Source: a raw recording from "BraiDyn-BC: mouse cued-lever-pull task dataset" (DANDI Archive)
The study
25 water-restricted, head-fixed mice learned over 15 sessions to pull a lever with the right forelimb after a tone for water, during wide-field cortical calcium imaging. They were also imaged at rest and, after training, under anaesthesia with sensory stimulation. The collection was made to relate cortex-wide activity to movement and learning.

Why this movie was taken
It samples awake rest after the day 15 task, with the mouse satiated, no tones or rewards, and the lever free. Female VG1-GC#53, VGluT1-Cre::Ai162, 129 days; GCaMP6s in excitatory neurons, through intact skull (population signal, not single cells). Olfactory bulbs top, visual cortex bottom, left hemisphere left. Left panel: blue-excited fluorescence, fixed contrast. Right: blue minus violet dF/F (reduces blood-flow signals; some remain on vessels), against each pixel's 25th percentile in the clip, -4.8% black to +28.9% white. Nine raw frames averaged per frame, about 0.3 s apart, 0-59.4 s. No scale. Lever pulls: 11.2, 11.7, 16.9, 28.2, 29.2, several between 30.0 and 35.2, 45.0, 58.3, 58.9 s; no licks. Load-sensor movement (session average 1; 2 s bins) is highest at 30-36 s, also raised at 10-12 and 58-59.4 s.

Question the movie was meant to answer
How does activity across dorsal cortex vary during uncued rest, and does it relate to spontaneous movement or lever pulls?

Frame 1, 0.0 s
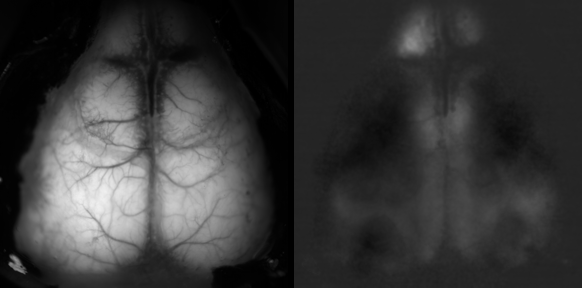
The dorsal cortex of an awake, head-fixed mouse is viewed through intact skull, with the olfactory bulbs in front, the motor and somatosensory areas behind them, the retrosplenial cortex flanking the midline and the visual cortex at the back. GCaMP6s brightens when calcium enters active excitatory neurons, so each patch sums many cells and their processes, and the sensor's decay smears brief firing over several tenths of a second (half-decay about 0.4-0.65 s in GCaMP6s transgenic mice [PMC4177405]). Callosal and thalamic connections usually keep the two hemispheres in step, while arousal and movement shift activity across the whole sheet. With no cues or rewards, this recording tests how much of that variation follows spontaneous movement and self-initiated pulls.

At this moment the cortex is in a quiet but regionally patterned state, more than 11 s before the first pull. Medial frontal cortex and, more weakly, the retrosplenial strips are modestly raised on both sides, as is cortex lateral to the visual areas. Lateral frontal and anterior somatosensory cortex sit below their low-activity baseline, and the central visual cortex is also dim. This near-symmetry suggests coordinated activity along the midline, perhaps internally driven. The olfactory bulbs are raised, possibly reflecting sniffing. The left looks stronger, but the right bulb is dimmer tissue and the corrected signal is damped there, so this is no evidence for uneven odour input.

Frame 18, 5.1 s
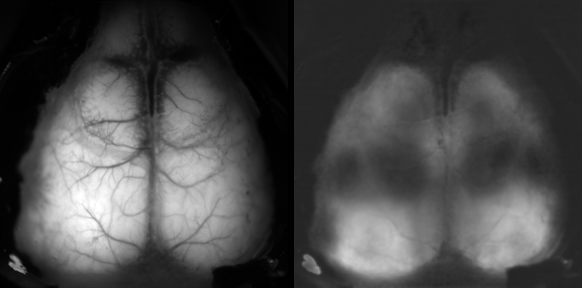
The cortex moves through several distinct activity patterns in five seconds, although no pull has occurred and this interval is not among the raised movement periods. The visual areas fire first. At 0.9 s the rise is uneven, clear on the left but only lateral on the right; by 1.2 s both are strongly active (about 15-20%), with the right medial-posterior part still left out, and by 1.8 s the surge is over. Activity then appears in anterolateral frontal cortex on both sides at 2.1 s, spreads weakly across most of the sheet at 2.4 s, and subsides by 3.3 s. At 4.2 s visual, retrosplenial and medial frontal cortex rise together while lateral frontal cortex stays low; the visual part collapses within 0.3 s. By 5.1 s both visual areas are active again and frontal cortex has joined, leaving somatosensory cortex comparatively quiet.

The midline-high, lateral-frontal-low pattern of 0.0 s thus partly returns at 4.2 s, supporting a recurring network mode. Arousal, eye movement, or whisking too small for the load sensor could also drive it. The olfactory bulb signal fades by 0.9 s and only weakly returns near 3 s, so it was brief.

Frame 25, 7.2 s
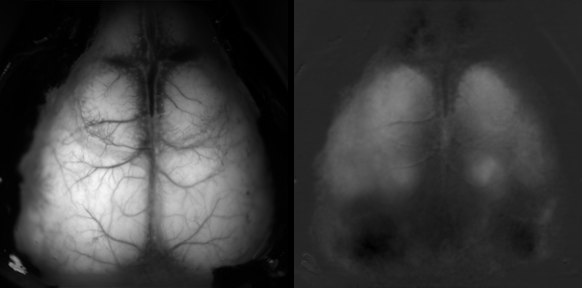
The cortex switches from a visual-frontal state to a sensorimotor one within about two seconds, with no pull and no raised movement-sensor reading. Anterolateral frontal cortex surges on both sides at 5.4 s and then fades. Visual activity outlasts it: it is first strongest along the posterior and lateral margins around dimmer centres, then peaks again at 6.0-6.3 s, filling the centre on the right. By 6.6 s it has roughly halved, and moderate activity is spread over nearly the whole sheet.

Somatosensory cortex, low until then, rises next: broadly on the left, but mainly as a compact patch on the right, probably in the hindlimb or trunk representation. By 7.2 s frontal cortex has rejoined it, while the visual areas have fallen below their low-activity baseline, as expected if firing there dropped and GCaMP6s calcium signals decayed. The dip is at least as deep before blood-flow correction, so the correction does not create it.

The patch could reflect a small postural shift or touch below the load sensor's resolution; internally generated activity is equally possible. Preparation for the 11.2 s pull seems unlikely four seconds ahead.

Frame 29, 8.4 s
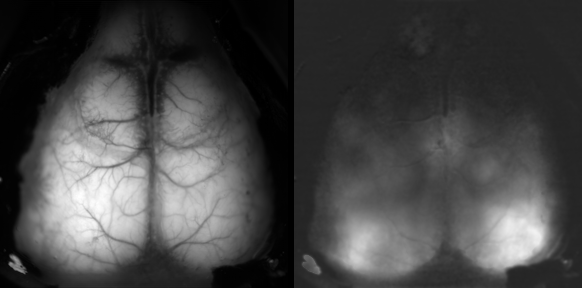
The cortex flips from a sensorimotor state to a visual one in about half a second, again with no pull or raised load-sensor reading. Frontal and lateral somatosensory cortex strengthen on both sides at 7.5 s, and activity is still high at 7.8 s as both visual areas reach a low. By 8.1 s frontal cortex has faded and visual cortex has risen on both sides. At 8.4 s visual cortex is strongly active, more on the right, and frontal cortex is near baseline.

The visual dip followed by strong activation suggests a quiet period ending in synchronous firing, as slow cortical fluctuations can produce in quiet wakefulness. An unmeasured eye movement or change in visual input could do the same. Frontal activity drops by about 40% in the first 0.3 s and three quarters in 0.6 s, equally steeply before blood-flow correction, so it fits firing that stopped abruptly followed by sensor decay.

The right somatosensory patch weakens but remains at the same site, supporting a local representation. Midline cortex behind the frontal areas also rises, although vessels there may contribute.

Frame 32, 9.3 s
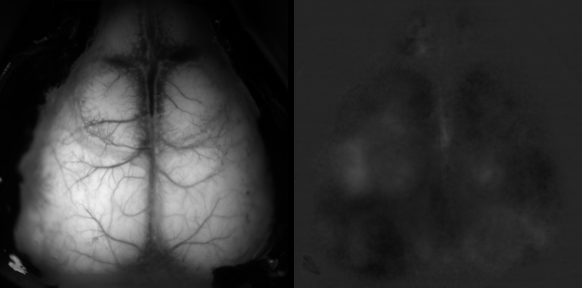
The synchronous visual activation ends without sustained firing, and the cortex enters a low state with only local somatosensory activity. The left visual area fades first and lies below its low-activity baseline by 9.3 s, while the right, which was stronger, is still raised at 9.0 s and then falls close to baseline. So steep a fall implies that firing dropped soon after 8.4 s, leaving mainly calcium clearance and sensor decay. Frontal cortex also dips on both sides, as does right lateral somatosensory cortex.

Against this decline, left lateral somatosensory cortex becomes active by 9.0 s and persists at 9.3 s, probably in whisker (barrel) cortex. With no matching rise on the right, right-sided whisker contact or whisking is plausible, but no whisker data test this. The compact right patch persists faintly, opposite a weak medial patch on the left, fitting paired hindlimb or trunk representations. The narrow midline remnant may be vascular. The pull is still almost 2 s away, and frontal cortex shows no build-up.

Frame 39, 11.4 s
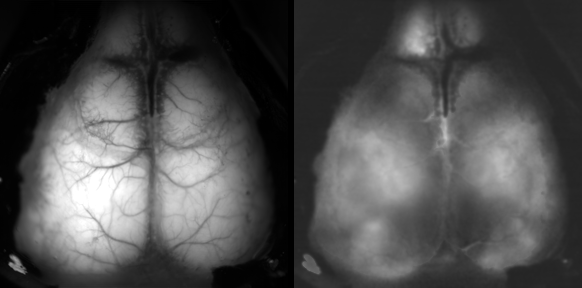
The cortex goes from a deep quiet state to broad bilateral activation as the mouse starts to move. Until 10.2 s, visual and medial frontal cortex lie below their low-activity baseline and the left whisker-area signal fades. Lateral and forelimb somatosensory cortex and the bulbs begin to rise at 10.5 s, about half a second before the 11.2 s pull. By 10.8 s the visual areas have joined, and activity is still climbing at 11.4 s.

The load sensor is raised at 10-12 s, so this probably reflects a whole-body movement that includes the pull, plus arousal and sniffing; 2 s bins cannot show which came first. A right-forelimb command alone would favour the left hemisphere, yet both rise. Retrosplenial and medial parietal cortex rise on the same schedule but stay weak, so they participate little rather than late. The left lateral site active at 9.3 s is among the first to rise. The sharp midline and vessel brightening is probably residual blood-flow or motion signal.

Both bulbs rise together, consistent with sniffing; the apparent left excess again follows the right bulb's dimmer, damped signal.

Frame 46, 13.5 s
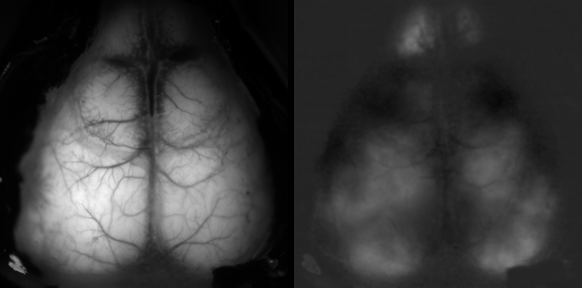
The movement-associated activation peaks at 11.7-12.0 s, around the second pull, then subsides as the raised load-sensor period ends. Medial somatosensory cortex peaks strongly on both sides (about 25%), including the compact right site seen earlier, so feedback from the limbs and trunk during a whole-body adjustment is a likelier source than a right-forelimb command alone. Retrosplenial and medial parietal cortex stay below 10%. Most of the signal is lost by 13.5 s, as expected if firing dropped and GCaMP6s calcium signals decayed.

Regions disengage unequally. Anterolateral frontal cortex, only modestly recruited, falls to its low-activity baseline by 12.6 s and about 3% below it by 13.2 s, while somatosensory cortex is still raised. This suggests reduced firing after movement. The dip is similar before blood-flow correction. Visual cortex fades slightly more slowly, perhaps through lingering arousal or visual input. The olfactory bulbs also remain raised, so sniffing may continue.

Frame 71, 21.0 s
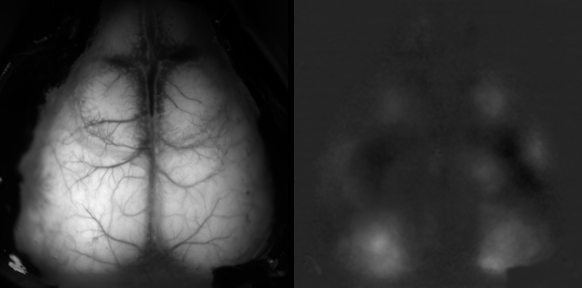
The cortex recovers from a post-movement low, activates broadly around the 16.9 s pull, then returns to regional fluctuations. By 14.7 s most areas lie below their low-activity baseline. At 15.3 s the retrosplenial strips and medial frontal cortex rise on both sides while visual cortex stays low, so these regions can separate.

Anterolateral frontal cortex then rises on both sides by 16.5 s, before the 16.9 s pull, while right visual cortex falls deeply. It is waning by 17.4 s, when somatosensory cortex is active in both hemispheres, strongest in its forelimb and lateral parts. A frontal-then-somatosensory order fits a motor drive followed by limb feedback, though one pull cannot establish it. The load sensor is moderately raised in this period, about 1.7 times the session average against 0.4-0.5 before and after, so some body movement accompanies the pull.

Somatosensory cortex falls low by 18.6 s, reactivates bilaterally at 19.8 s without a pull, and falls again by 21.0 s, when small paired frontal foci appear. Visual cortex remains raised in all three frames, suggesting partly independent drive.

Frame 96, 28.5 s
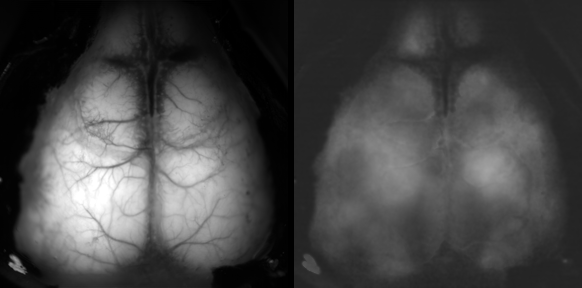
The cortex runs through separate frontal and visual activations without a pull, then falls quiet and activates broadly around the 28.2 s pull. By 22.2 s frontal and lateral somatosensory cortex are strongly active on both sides while right visual cortex is suppressed; frontal activity here is more than twice that at 28.5 s, so it is no specific sign of pulling. It returns at 23.1 s and wanes by 24.6 s as weak visual foci emerge. At 25.8-26.1 s posterior cortex is strongly active, with retrosplenial and medial frontal cortex raised and anterolateral frontal cortex low, supporting the recurring network mode.

By 27.3 s somatosensory cortex is deeply low, especially on the right. At 28.5 s both hemispheres and the bulbs are raised, strongest in medial somatosensory cortex, including the compact right site. This resembles 11.4 s more than the lateral pattern at 17.4 s, so pulls have no fixed map. The load sensor is moderately raised at 28-30 s (1.9 against 0.3 before), so limb and trunk feedback from a small body movement, plus arousal, is plausible.

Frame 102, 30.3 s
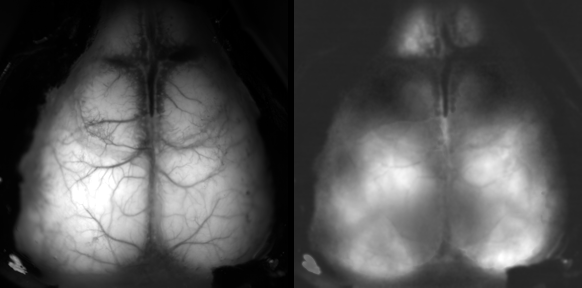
The cortex moves from broad activation into a strong somatosensory-visual state as isolated pulls become a bout of pulling and body movement. Medial somatosensory cortex strengthens on both sides by 29.1 s, dips slightly at 29.7 s, then climbs again at 30.0-30.3 s as the repeated pulls begin. Staying high for almost 2 s requires continued firing, not just GCaMP6s decay, and repeated limb and trunk feedback is a likely source.

Visual cortex joins later. On the right its margins rise around a dimmer centre before strong posterior activation at 30.3 s, perhaps through arousal or changing visual input. Retrosplenial cortex remains comparatively weak, and the bulbs stay active, consistent with sniffing.

Anterolateral frontal cortex fades from 29.1 s and is back at its low-activity baseline by 30.0 s. It therefore disengages while pulling begins, but does not show the clear dip below baseline seen at 13.2 s. Residual blood-flow signal probably contributes to the midline vessel brightening.

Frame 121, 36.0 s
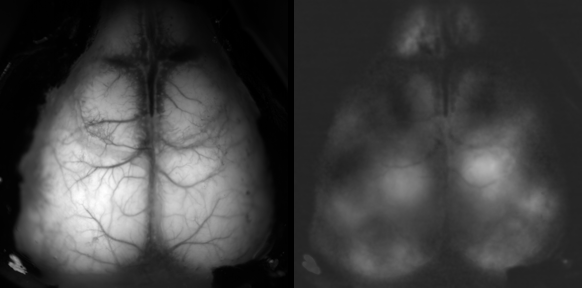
The cortex stays engaged throughout the pulling bout, but its areas follow different time courses. Somatosensory and visual cortex peak together at 31.2 s. Visual cortex then falls steeply by 33.0 s although pulls and load-sensor movement continue, so its drive is probably an arousal or visual transient near bout onset that adapts, not movement itself.

Medial somatosensory cortex declines more slowly and remains clearly active at 35.1 s, near the last pull, as repeated limb and trunk feedback would produce. The compact right site stands out most at 32.1-33.0 s. Its strength opposite the left body argues against right-forelimb feedback alone and suits bracing or stepping by other limbs. By 36.0 s only paired foci remain prominent, from waning input plus GCaMP6s decay.

A posterolateral patch beside visual cortex brightens on the right by 35.1 s, perhaps whisker-related. The bulbs stay raised until 35.4 s, then fall by half in 0.3 s, consistent with sniffing that stops with the bout. Anterolateral frontal cortex stays within about 1-2% of its low-activity baseline throughout while its neighbours are strongly active, so it is left out of the movement response rather than suppressed; before blood-flow correction it is slightly raised.

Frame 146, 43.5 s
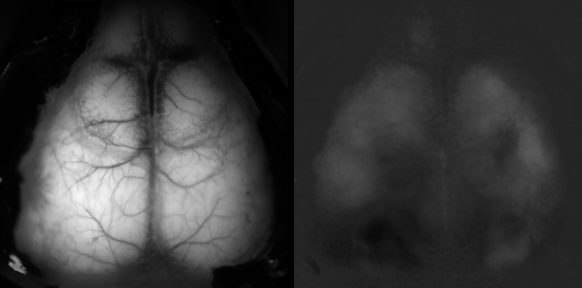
The cortex leaves the movement state and returns to spontaneous frontal and visual activations, with no pull and no raised load-sensor period. By 37.2 s the olfactory bulbs have fallen to near baseline, as if sniffing eased, and visual and lateral somatosensory cortex are low. Anterolateral frontal cortex, left out of the bout, rises on both sides at 37.5-37.8 s while visual cortex is at its lowest, eases, then climbs to strong bilateral activity (about 18%) with lateral somatosensory cortex at 39.6-40.5 s. Frontal activation here is thus better tied to an internal state, or unmeasured face or whisker movement, than to pulling.

The compact right site outlasts its left partner, which is at baseline by 37.5 s while the right still stands out from its surroundings. A held posture or local recurrent firing could sustain it. Both sites then rise again as part of the broad activation near 39 s, so the signal there at 39.6 s is not simply left over from the bout.

Visual activity appears first at the posterior margins, surges on both sides at 40.8 s (15-20%) with retrosplenial and medial frontal cortex while frontal cortex is still high, and is mostly gone by 41.4 s. Nearly everything is low at 42.3 s, deepest in left visual and right lateral somatosensory cortex. Frontal and lateral somatosensory cortex rise modestly again by 43.5 s; with such rises common without pulls, this need not be preparation for 45.0 s.

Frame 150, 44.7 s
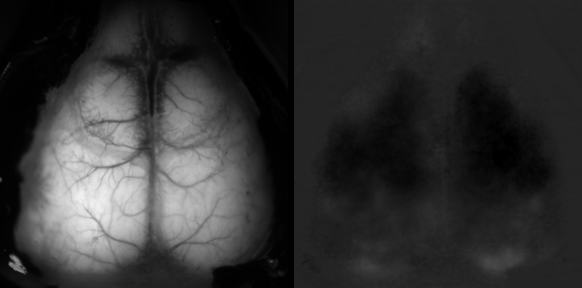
The cortex passes from a weak frontal-lateral activation into a deep sensorimotor low just before the 45.0 s pull. Frontal and lateral somatosensory activity peaks at 43.8 s and retreats to the lateral rim by 44.1 s, as left visual cortex recovers from its dip and foci appear at the posterior visual margins on both sides. The retrosplenial strips rise modestly, then fade by 44.7 s. By then medial motor and somatosensory cortex are well below their low-activity baseline, deepest on the right, while the anterolateral frontal rim is close to baseline and the visual foci persist.

Such a bilateral fall within 0.9 s suggests a coordinated loss of firing, perhaps from shared thalamic or neuromodulatory drive; it is similar before blood-flow correction. It supports reading the 43.5 s rise as non-preparatory: no slow build-up is visible 0.3 s ahead, though a brief or sparse motor command could escape this slow population signal. Similar lows preceded the 11.2 and 28.2 s pulls, but with few pulls this could be chance.

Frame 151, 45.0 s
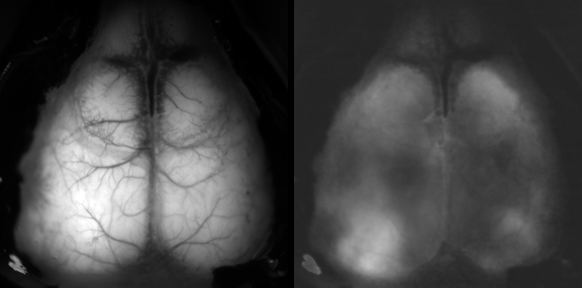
The cortex leaves its deep low in a single 0.3 s step and activates on both sides around the 45.0 s pull. So abrupt a rise implies near-synchronous firing across many areas, perhaps an arousal-linked rebound. Frame averaging hides whether it leads or follows the pull, and the sharp midline vessel edges suggest that slight brain motion adds to it.

The pattern differs from earlier pulls. Frontal cortex rises strongly on both sides, slightly more on the right, so this is not simply a left-hemisphere command to the right forelimb. Medial somatosensory cortex, prominent at 11.4 and 28.5 s, is still comparatively dim. The load sensor is moderately raised at 44-46 s (1.9 against 0.6 before), so body feedback is expected and this region may simply lag.

Left visual cortex is the most active region, expanding from its posterior focus, whereas the right has a weaker lateral patch and its posterior focus no longer stands out. This resembles 0.9 s, before any pull, so uneven visual input or internal drive is likelier than pulling itself.

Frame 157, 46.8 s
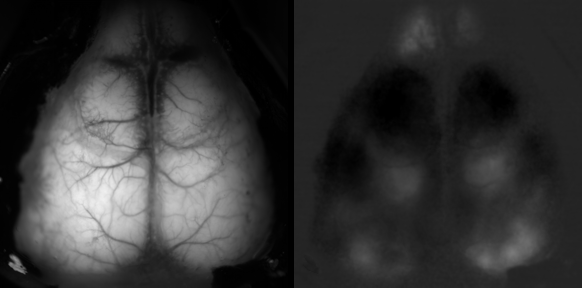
The cortex passes activity from frontal to somatosensory areas after the 45.0 s pull, then falls into a low that spares a few sites. By 45.3 s almost the whole sheet is raised. Frontal cortex is already waning at 45.6 s as somatosensory cortex peaks, and by 46.5 s it is about 5% below its low-activity baseline, deeper than at 13.2 s. Unlike during the 30-36 s bout, when it only returned to baseline, this is a true undershoot, and it is as deep before blood-flow correction; withdrawn drive or local inhibition is plausible.

Medial somatosensory cortex was therefore lagging at 45.0 s, not weakly engaged. Its paired compact sites outlast lateral somatosensory cortex and remain faintly at 46.8 s, fitting limb or trunk feedback from the small body movement that the load sensor registers at 44-46 s.

The bulbs rise from 45.3 s and stay raised, consistent with sniffing joining an arousal response. Visual dominance switches from left to right by 46.2 s, so the left bias was transient rather than a fixed hemispheric difference.

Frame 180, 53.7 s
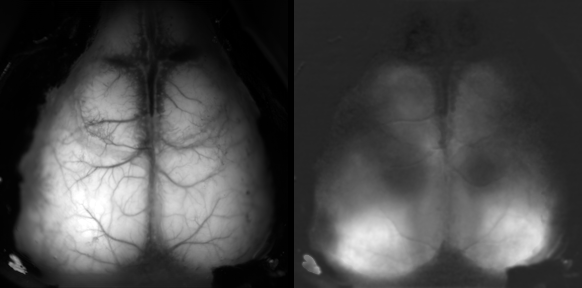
The cortex settles out of the pull response and then produces strong frontal and visual activations with no pull or raised load-sensor reading. By 48.0 s the paired medial somatosensory sites have faded and lateral somatosensory cortex is deeply low. At 48.6 s anterolateral frontal cortex jumps on both sides from below baseline to about 20% in one 0.3 s step, its strongest activation so far, with medial frontal and retrosplenial cortex modestly raised; it has halved by 49.2 s and is gone by 49.8 s. So large a burst without a pull shows again that frontal activation is no marker of pulling. Unmeasured whisking or face movement, or shared thalamic drive, could cause it.

After a brief frontal flicker at 50.4 s, visual cortex rises at 51.3-51.6 s, and the frontal band returns beside it at 51.9-52.2 s, so the two need not alternate. Visual cortex then surges by 53.7 s with retrosplenial and medial frontal cortex.

The surge also brightens the uncorrected fluorescence, so it is not just a correction artefact. Synchronous thalamocortical drive, an eye movement or visual input could cause it; such strength at rest weakens the bout-related explanation of the 31.2 s visual peak. The compact somatosensory sites stay dim even now and the bulbs are low, fitting little body feedback and less sniffing.

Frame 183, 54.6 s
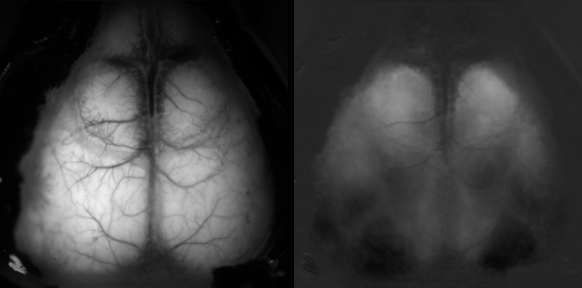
The cortex flips from the visual surge to a frontal and lateral somatosensory state within 0.9 s, with no pull or raised load-sensor reading. Visual activity has lost more than half its strength by 54.0 s. By 54.3 s its centres are dim while weak margins remain, and by 54.6 s both visual areas lie below their low-activity baseline. Firing probably stopped almost together across them. The surges at 1.2 and 40.8 s also lost about half or more in 0.3 s, so abrupt endings are typical of these events. The undershoot is deeper before blood-flow correction, so blood volume rising after the surge probably explains part of it.

Anterolateral frontal cortex stays low until 54.3 s, then rises on both sides in one 0.3 s step along with lateral somatosensory cortex, where a faint left focus, probably whisker cortex, came first. With the sheet nearly even in between, this looks more like a switch than a wave spreading forward; shared thalamic or neuromodulatory drive, or unmeasured whisking, could cause it. The retrosplenial strips remain faintly raised, again separating from visual cortex. The compact somatosensory sites stay dim, and the next pull is almost 4 s away, so preparation is unlikely.

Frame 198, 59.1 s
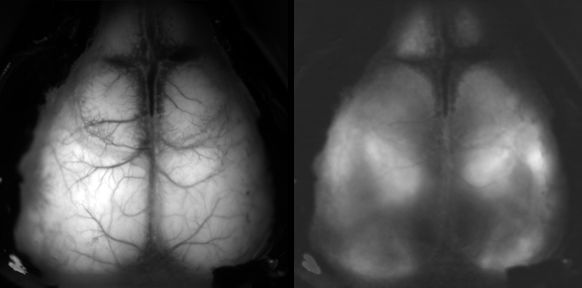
The cortex passes through a frontal burst, a deep low and a broad frontal-visual activation before movement brings in a distinct somatosensory state. Frontal activity wanes at 55.2 s but flares again at 55.5 s along the anterolateral rim (about 10%) while the rest of the sheet falls. Posterior cortex reaches its deepest low at 55.8 s, and by 56.1 s almost everything is low. By 57.0 s frontal and visual cortex rise together while the medial somatosensory sites stay dim; a shallower low follows. Left visual cortex leads out of it at 57.9 s, while frontal cortex is still below baseline, and dominates at 58.2 s, around the onset of the 58.3 s pull, where the right did at 57.0 s, so neither bias is fixed.

By 59.1 s medial somatosensory cortex is strongly active on both sides, along with lateral somatosensory cortex and the bulbs. With two pulls and a raised load sensor, limb and trunk feedback plus sniffing is plausible. Retrosplenial cortex remains weak. Frontal cortex is still moderately raised, so it can take part during movement.

The deepest low preceded this pull by over 2 s, weakening the link suggested at 44.7 s. Strong medial somatosensory activity tracks movement better than frontal or visual activity, which recur without it.

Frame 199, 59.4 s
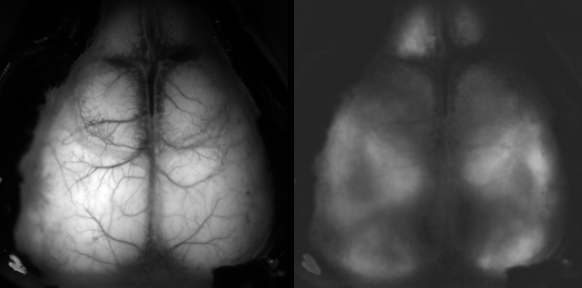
The cortex begins to withdraw frontal activity while sensory areas stay engaged, 0.5 s after the 58.9 s pull and with the load sensor still raised. Frontal cortex loses more than half its signal in one 0.3 s step, about equally on both sides, yet remains slightly above its low-activity baseline. This supports the frontal decline after movement seen at 13.2 s, and resembles the sequence after 45.0 s, but the clip ends before showing whether full suppression follows. Reduced drive or local inhibition is plausible; the fall is just as steep before blood-flow correction and no faster than frontal falls at rest, as at 52.5 s.

Medial and lateral somatosensory cortex dims more modestly on both sides, fitting waning but not finished body feedback plus sensor decay. Visual cortex largely holds, strongest at the right posterolateral margin, and the bulbs stay strongly active, consistent with continued sniffing. Movement therefore engages areas on separate time courses, over fluctuations that also occur without it.

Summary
In this awake resting mouse, GCaMP6s reports summed calcium from excitatory neurons, and dorsal cortex never settles into one baseline. The hemispheres stay largely in step (left-right correlation 0.85-0.98 across areas), probably through callosal and shared thalamic or neuromodulatory input. Without pulls, two kinds of brief activation recur: anterolateral frontal with lateral somatosensory cortex (7.5, 21.9, 40, 48.6 s) and visual cortex, often with retrosplenial and medial frontal cortex (1.2, 8.4, 25.8, 40.8, 53.7 s). They sometimes succeed each other and sometimes coincide (5.1, 57.0 s), and in quiet periods they are uncorrelated, so they look like independent events rather than a fixed alternation. Near-global lows fall between them (15.0, 42.3, 55.8 s).

Movement adds a different pattern. Both hemispheres activate broadly around the 11.2 s pull, with medial somatosensory cortex strong and retrosplenial cortex weak. During the 30-36 s bout, somatosensory and visual cortex peak near 31.2 s; visual activity then falls while medial somatosensory activity persists to about 35 s, probably through body feedback. Anterolateral frontal cortex stays near its baseline. Around 45.0 s frontal and left visual cortex activate first, medial somatosensory cortex follows, and a frontal low remains at 46.8 s. At 58-59.4 s somatosensory cortex and the olfactory bulbs engage again as frontal activity begins to fall.

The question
The movie answers this partly. Activity varies strongly during uncued rest, mostly in bilateral patterns that occur without pulls or raised load-sensor readings (8.4, 22.2, 39.6, 48.6, 53.7 s). It also relates to movement. Across the 2 s bins, load-sensor movement correlates with medial somatosensory cortex (0.87) and the olfactory bulbs (0.85), less with visual cortex (0.65), and not with anterolateral frontal cortex (-0.16). The long bout weighs heavily in these values, but another rest recording from the same mouse before training shows the same order (0.62 for medial somatosensory, -0.45 for frontal cortex).

Every pull falls in a bin with a raised load sensor, modestly for 16.9, 28-29 and 45.0 s, so pulls are not separable from body movement. Pulls have no fixed map: the 16.9 s pull was preceded by frontal activity and followed by a lateral pattern, the 45.0 s pull began with frontal and left visual cortex, and neither hemisphere consistently dominates. Some areas rise up to about half a second before the 11.2, 16.9 and 58.3 s pulls, but different areas each time, and similar rises occur without pulls. One minute, few clustered pulls, 2 s load-sensor bins and unmeasured whisking, sniffing and pupil prevent separating command, feedback and arousal; residual blood-flow and motion signals add uncertainty.

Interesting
1. Anterolateral frontal cortex is the region least tied to movement here. It falls below its low-activity baseline after some movements (13.2, 46.5 s), only returns to baseline during the long bout, and reaches its strongest activation (about 20%, 48.6 s) with no pull. In this mouse's lever task the same area rises with pulling and licking, so the dissociation may belong to uncued rest. Withdrawn drive or local inhibition could cause the lows, which are equally deep before blood-flow correction; I am fairly sure of the pattern, unsure of its cause. Electrode recordings with inhibitory-cell imaging across many pulls would test it.

2. The compact paired medial somatosensory sites outlast nearby activity (46.8 s), and after the long bout the right one outlasts the left by at least a second (37-38 s). Their position fits hindlimb or trunk cortex, perhaps during held posture; confidence is moderate. Limb video and mapping by hindlimb and trunk touch would test this.

3. Visual cortex surges to 15-25% without recorded movement and typically loses half or more of that within 0.3-0.6 s, and visual bias changes sides (left at 45.0 s, right at 46.8 s). The surges appear before training too. Eye movements, visual input or internal thalamocortical events could drive them. The pattern is clear, its cause uncertain; eye and pupil tracking in darkness would help separate them.

